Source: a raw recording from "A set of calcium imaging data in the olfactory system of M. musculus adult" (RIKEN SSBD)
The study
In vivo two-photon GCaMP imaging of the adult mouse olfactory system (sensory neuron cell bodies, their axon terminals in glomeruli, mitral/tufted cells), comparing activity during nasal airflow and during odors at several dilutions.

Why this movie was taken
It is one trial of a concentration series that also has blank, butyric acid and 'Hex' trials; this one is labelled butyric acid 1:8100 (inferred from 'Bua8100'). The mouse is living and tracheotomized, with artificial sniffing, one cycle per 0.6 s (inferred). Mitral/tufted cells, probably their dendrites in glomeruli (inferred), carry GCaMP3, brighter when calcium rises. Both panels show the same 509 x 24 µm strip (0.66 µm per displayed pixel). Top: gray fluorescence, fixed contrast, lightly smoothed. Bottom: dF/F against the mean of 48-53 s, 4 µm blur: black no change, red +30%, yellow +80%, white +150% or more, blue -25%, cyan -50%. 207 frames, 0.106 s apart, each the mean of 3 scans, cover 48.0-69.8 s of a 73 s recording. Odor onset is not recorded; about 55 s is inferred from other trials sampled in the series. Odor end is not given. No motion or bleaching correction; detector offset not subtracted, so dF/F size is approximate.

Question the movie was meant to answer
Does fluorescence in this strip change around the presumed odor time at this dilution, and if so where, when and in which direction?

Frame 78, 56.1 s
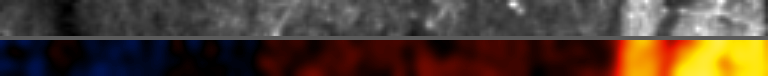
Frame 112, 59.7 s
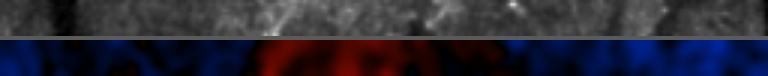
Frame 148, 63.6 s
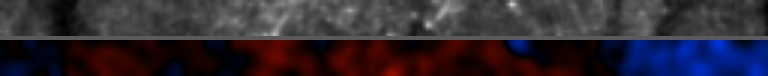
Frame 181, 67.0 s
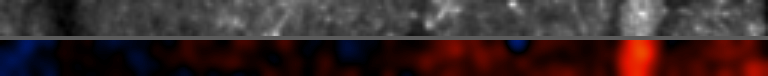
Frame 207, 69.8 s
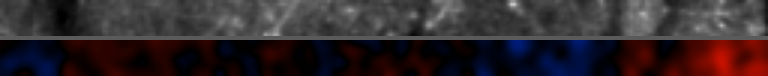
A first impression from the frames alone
Excitation, lasting suppression and growing sniff-locked rebound in the same tufts. Seen: from about 54.9 s both territories exceed 100%. By 57-58 s they return to their mean, then lie below it for about 7-9 s, and from about 65-66.5 s they burst at the sniff interval. The suppression outlasts the excitation about threefold, and the late bursts far exceed the roughly 5% pre-odor swing. Earlier notes report that one blank trial lacked the surge, the dip and the late bursts. Inference: a strong input triggers inhibition or adaptation that also removes ongoing airflow drive, and the network returns with higher gain. Residual butyric acid leaving the nose could instead drive the late bursts.

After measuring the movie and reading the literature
Smell circuit falls silent, then bursts back
After butyric acid briefly excites two neighbouring smell-processing units in one mouse's brain, both lose their normal response to each sniff for several seconds and then regain it, usually much stronger, with one unit now peaking about a tenth of a second earlier in the sniff; whether leftover odor drives the return is undecided.

Mitral and tufted cells carry odor signals from the olfactory bulb to the cortex, and even without odor they follow each sniff because airflow stimulates the nose. What drives the late bursts cannot be settled here: there is no odor trace and no recording of the sensory input. What is seen is clear. When butyric acid arrives, two neighbouring territories, probably two glomeruli, more than double their fluorescence, return to baseline by about 57.5 s, sink a quarter below it, and later burst with every sniff.

The dip is more than a lower level. The sniff rhythm falls from about 21% peak-to-peak to 3-5%, while the middle of the strip keeps 25%. That argues against movement, focus loss or a stopped pump. It then returns at 46-60%. This sequence appears in 3 of 3 butyric acid movies and 0 of 2 others, all from one mouse. The enlarged bursts hold in 3 of 3 for the left territory and 2 of 3 for the right.

The first reader needs correcting. The pre-odor swing is 21%, not 5%. The blank does contain a moderate sniff-locked rise from 55 to 61 s, of unknown cause, though no long dip and no late bursts. Falls in other trials suggest that odor ended near 61.3 s, so suppression begins during odor and outlasts it.

In the left territory the returning bursts also peak 73-134 ms earlier in the 599 ms sniff, in 3 of 3 butyric movies; the right moves 30 ms or less. Pre-odor windows vary by 9 ms or less. The shift exists before the bursts grow, so stronger gain alone does not explain it.

I favour a refractory state after strong input, probably with reduced sensory drive. For the bursts, over-recovery to airflow is only slightly ahead of lingering odor. Recovery was not later after stronger odor, which favours the former. Against it, a Hex-excited territory shows enlarged, earlier late bursts without ever falling silent. Other strongly excited territories lost rhythm without rebounding, so this is no general rule.

Averaging three scans and cropping a narrow strip cannot create a shift in one territory alone. Suppression, rebound and peripheral adaptation are known; the nearest paper opened reports rebound in interneurons (also 24, 29, 31). The likely source paper, Iwata et al. 2017, was not readable. A measured odor trace, repeats and imaging of sensory terminals would decide.

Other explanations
1. Residual odor drives the late bursts (0.40). For: the Hex territory at x 180-256 stays +80 to +93% with enlarged, earlier bursts well after 61.3 s; the L1 region stays +31 to +43% late at 1:100 and 1:300; bursts rise as odor would thin; A and B respond to weak input in blank and Hex. An odor-driven phase could explain A's shift. Against: return not ordered by dose; L1 near baseline in the main movie while A and B burst; no shift of A in the blank window, though the blank's stimulus is unknown.
2. Inhibition of output cells with rebound, sensory input intact (about 0.25, within the account of the silent phase). Against: loss of airflow rhythm, and the glutamate evidence in PMC8059884. Not excluded.
3. Early-firing tufted cells recover before mitral cells, moving A's peak earlier (0.2; compatible with either). Not resolvable here; tufted-early, mitral-late firing is established knowledge.
4. Motion, focus, bleaching, blood flow (0.03). Against: stable image, neighbours keep rhythm, sharp borders, butyric movies only. Slow axial drift was not measured directly.
5. Display or projection (0.02). Averaging 3 scans leaves about 5.7 samples per sniff and lowers all amplitudes alike; it cannot shift A alone by 70-130 ms. dF/F size depends on the unsubtracted offset, but dip and burst ratios within a region do not reverse. The narrow strip and 22 s excerpt hide whole glomeruli and what follows 69.8 s. Peaks are clipped.
6. Sniff pump change (0.03): period 0.598-0.600 s, middle phase within 13 ms late in the butyric movies.

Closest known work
Nearest opened: PMC3578271 (at passages): juxtaglomerular neurons inhibited by odor, with rebound spiking above baseline at odor end in 4 of 7, and OFF cells. Same: suppression then rebound. Differs: interneurons, no initial surge, rapid resumption, no sniff phase. What is left as new: seconds-long loss of airflow rhythm in output-cell glomeruli, and a timing change in one of two on return.
PMC8059884 (opened at passages): output-cell suppression usually accompanied by reduced glutamate; cites sensory adaptation. Differs: no post-odor loss of airflow rhythm with shifted return in the passages read.
PMC8474650 (opened at passages): 62 of 500 output glomeruli with complex dynamics, including on-off responses (28), not seen at the input. Differs: no sniff phase in passages read.
PMC4585128 (opened at passages): 30 s odor reduces glomerular responses for minutes, attributed to sensory input. Differs: tests later odor responses, not airflow rhythm.
PMC7378796 (opened at passages): sniff-locking; says Iwata 2017 described phase advance with faster airflow. Differs: sniff rate constant here.
PMC4672005 (opened at passages): concentration and adaptation; cites Patterson 2013 'odor afterimage', which could not be opened (PMC3761593).
PMC6397952 (opened at passages): responses to concentration decrements within a sniff. Differs: not a multi-second dip.
PMC5890244 (opened at passages): strong ligand gives a stereotyped early transient. Same: transient. Differs: no dip-rebound.
Lecoq 2009, peripheral adaptation: known from citation only, not opened.

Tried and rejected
Measurements against the reading: (a) Hex x 180-256 has enlarged, earlier late bursts with no dip; (b) left glomerulus at 1:100 and 1:300, and Hex x 256-400, strongly excited but no rebound; (c) B barely overshoots at 1:300; (d) outside the butyric movies, columns shifted earlier by more than 50 ms also occur, 3 of 31 in the blank (weak rhythm, 8-14) and 7 of 31 in Hex, so the shift's confinement to A holds only for the butyric movies; (e) A's shift varies with fit, 117-134 ms in the main movie.
Rejected: motion and saturation as cause of the dip; the claim that the blank lacked any surge; 5% pre-odor swing. Not interpreted: odor-window phase of A and B (very wide intervals) and pixel-map correlations (inconsistent). Dose-ordered recovery was sought and not found. Hex gray baseline is about half that of the others (cause unknown), so its percentages compare poorly. A check failed; checks were refused, searches spent.

